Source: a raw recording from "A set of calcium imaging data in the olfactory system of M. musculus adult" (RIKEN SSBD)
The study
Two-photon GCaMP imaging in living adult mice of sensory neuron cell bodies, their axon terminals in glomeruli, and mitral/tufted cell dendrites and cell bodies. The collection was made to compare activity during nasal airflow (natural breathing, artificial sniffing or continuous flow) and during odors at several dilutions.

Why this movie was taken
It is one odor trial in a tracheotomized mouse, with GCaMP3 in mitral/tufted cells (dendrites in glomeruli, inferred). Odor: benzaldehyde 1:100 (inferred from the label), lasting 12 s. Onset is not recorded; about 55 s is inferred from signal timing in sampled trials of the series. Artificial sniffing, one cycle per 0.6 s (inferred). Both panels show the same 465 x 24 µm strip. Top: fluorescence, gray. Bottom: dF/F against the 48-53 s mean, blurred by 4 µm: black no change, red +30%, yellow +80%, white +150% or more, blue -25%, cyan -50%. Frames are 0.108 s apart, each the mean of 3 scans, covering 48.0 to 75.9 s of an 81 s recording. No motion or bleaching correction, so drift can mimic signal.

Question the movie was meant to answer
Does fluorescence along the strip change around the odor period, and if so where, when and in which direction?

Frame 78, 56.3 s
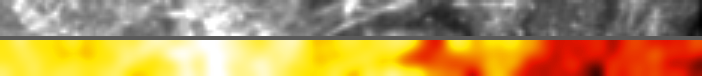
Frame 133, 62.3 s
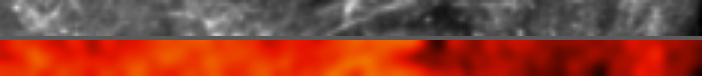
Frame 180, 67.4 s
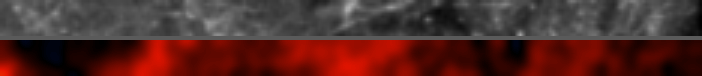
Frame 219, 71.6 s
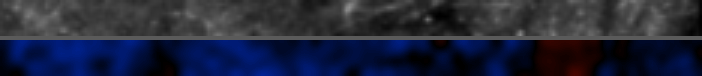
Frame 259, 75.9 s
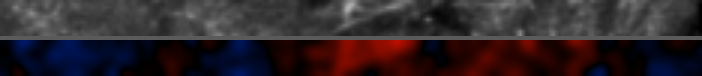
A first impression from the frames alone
Borders between tufts keep their odor signal for over a second and largely escape the undershoot, while bright cores fall below baseline. Seen: at 67.9 and 68.7 s islands in the dim gap regions remain roughly 10-15% above baseline while the bright quiet-end core is already below it. The kymograph, whose line runs through the first gap, shows a tail until about 68.7 s and then values close to baseline, where neighbouring cores stay 5-15% low. Inference: border elements such as external tufted cell bodies, or dendrites passing to other glomeruli, may stop later and lack the post-odor inhibition that acts in the tufts. The main rival is a small focus change. Defocus dims bright structures and brightens dark gaps, and the post-odor map looks partly like the inverse of the resting image. This pixel-scale signature bears directly on whether the undershoot is physiological.

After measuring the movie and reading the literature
Dim gaps beside glomeruli switch off late
When the odor ends, a dim gap between presumed glomeruli of the mouse olfactory bulb loses its calcium signal about 0.4-0.5 s later than the quiet-end tuft in 4 of 4 trials of one field, but it is clearly later than the brightest tuft in only 1 of 4, so borders have no special late signal.

At odor end the strip does not switch off together, but borders are not what sets the late part. The decisive comparison is gap against the strongest tuft, and it fails: both gaps are clearly later in 1 of 4 trials, the first reader's own, and the last trial cannot decide. The gaps undershoot in 4 of 4, one of them deeper than the strong core in 3 of 4.

What does hold is narrower. The first gap half-decays 0.52, 0.40, 0.35 and 0.38 s after the quiet-end core, and the second 0.34, 0.32, 0.28 and 0.32 s after the middle tuft: 4 of 4 trials, under all 27 analysis settings, in colour and gray panels and after registration. The strong tuft between them is late too in trials 1-3. A third dark gap is about 0.2 s late in 3 of 4, so darkness may contribute a little.

Focus is the chief artefact. Fine contrast drops after odor, the image shifts by up to 0.6 µm, and local late signal is inversely related to resting brightness. Yet simulated blur is 2-4 times too weak for gap versus quiet-end core, and template correction leaves a 0.11-0.17 difference in 4 of 4. The same correction leaves no consistent gap versus strong-core difference, so the fine border pattern may be optical. Averaging and display blur are too small to make the delays; axial spill-over from the strong tuft could contribute and was not testable.

The first gap follows sniffs about half as strongly as the strong core for its level, and the second about two-thirds (4 of 4). This does not prove a slow compartment: the middle tuft follows sniffs as weakly as the second gap in 2 of 4, yet ends early. My earlier argument that neighbouring tufts cannot be mixed to give the gap tail also weakens, because the same mixing fails for the strong core itself; only a synthetic mixture is recovered. The sniff lag is dropped.

I favour (45%) a slower diffuse mitral/tufted signal over this territory; a late-ending strongest glomerulus with its flanks is close behind (30%). Cause, depth and cell type are untested. Late external tufted bodies are unlikely: tufted decay is fast, with no off response in almost 1000 pairs (PMC4219419). The nearest known result is glomerulus-dependent slow return after odor in glutamate signals on mitral/tufted dendrites (PMC8059884); only its sharing by dim gaps in one field is left as new. The source paper was not found. All trials share one field, mouse and odor.

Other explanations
1. Tuft-level difference: the strongest glomerulus ends late and gap1/gap2 are its flanks or carry its spill-over (about 30%). For: strong core minus left core +0.34, +0.48, +0.35 s in trials 1-3, median +0.52 s but undetermined in the last (-0.12 to +1.02). Against: gap2 fluctuates more with middle; gap1 follows sniffs half as much as strong core.

2. Focus change or drift as sole cause (about 10%); contribution to the fine pattern likely (about 50%). For: fine contrast 0.80-0.87 of baseline at 67.6-69 s, shift up to 0.3 pixel (0.6 µm), local tail inversely related to resting brightness, r -0.53 to -0.68. Against: registration leaves the delays; blur/shift templates explain R2 0.12-0.29, leaving gap1 minus left core +0.11 to +0.17 in 4/4; the blur coefficient follows odor on and off, as activity would; synthetic blur gives about 0.05 for gap1 minus left core against 0.12-0.21 observed, i.e. 2-4 times too weak. After template correction gap1 minus strong core is +0.044, -0.023, +0.025, -0.003: nothing consistent.

3. Border external tufted cell bodies that stop late and escape inhibition (about 5%). For: position; gap3 also slightly late in 3 of 4. Against: strong core equally late in trials 2-3, gaps undershoot, and PMC4219419 reports fast homogeneous tufted decay and no off responses in almost 1000 pairs. Cell bodies are not resolved.

4. Other or mixed causes, about 10%. Chance is unlikely for gap versus fast tuft (4/4).

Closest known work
Nearest opened: PMC8059884 (passages): glutamate signals on M/T dendrites, some glomeruli returning to baseline rapidly after odor and others slowly. Same: offset time differs between glomeruli, suppression below baseline. Differs: glutamate, not gaps. Left as new: only that dim gaps in one field share the late offset of the adjacent strong tuft.
PMC4219419 (passages): decay and long-odor dynamics differ among tufted, mitral and glomerular-layer interneurons. Differs: cell bodies, no gap-versus-tuft map.
PMC6597857 (passages): sniff-linked diversity among mitral and tufted cells; glomerular neuropil as summed mitral and tufted dendrites. Differs: no long-odor offset map.
PMC3578271 (passages): juxtaglomerular OFF and inhibited cells, about 80% of responders within 20 µm of the border. Differs: true OFF rises, other cell types.
PMC3610170 (passages): GCaMP2 glomeruli, offset responses tied to sniffing.
PMC8474650 opened, no match to the words searched. PMC6175855: abstract only.

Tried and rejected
Neighbour-blend test as proof of a separate gap signal: withdrawn, since it also fails in the strong core and gap3. Sniff lag: withdrawn. Blur and shift templates and synthetic blur: too weak for gap versus left core, but they leave no consistent gap versus strong-core difference. Gaps as a separate spontaneous class: not seen. Right end (345-460 µm): post-odor behaviour differs between trials (sustained in trials 4 and 5, undershoot in 1 and 2), not used; exponential fits there fail in the last movie. Saturation under 2% of any frame, no duplicated frames. Raw-data processing: 3-scan averaging (0.108 s) is shorter than the 0.3-0.5 s delays; the 4 µm display blur is much smaller than the 24-30 µm gaps; colour decoding is not responsible, as the gray panel gives the same delays. A single-plane strip cannot exclude axial spill-over.

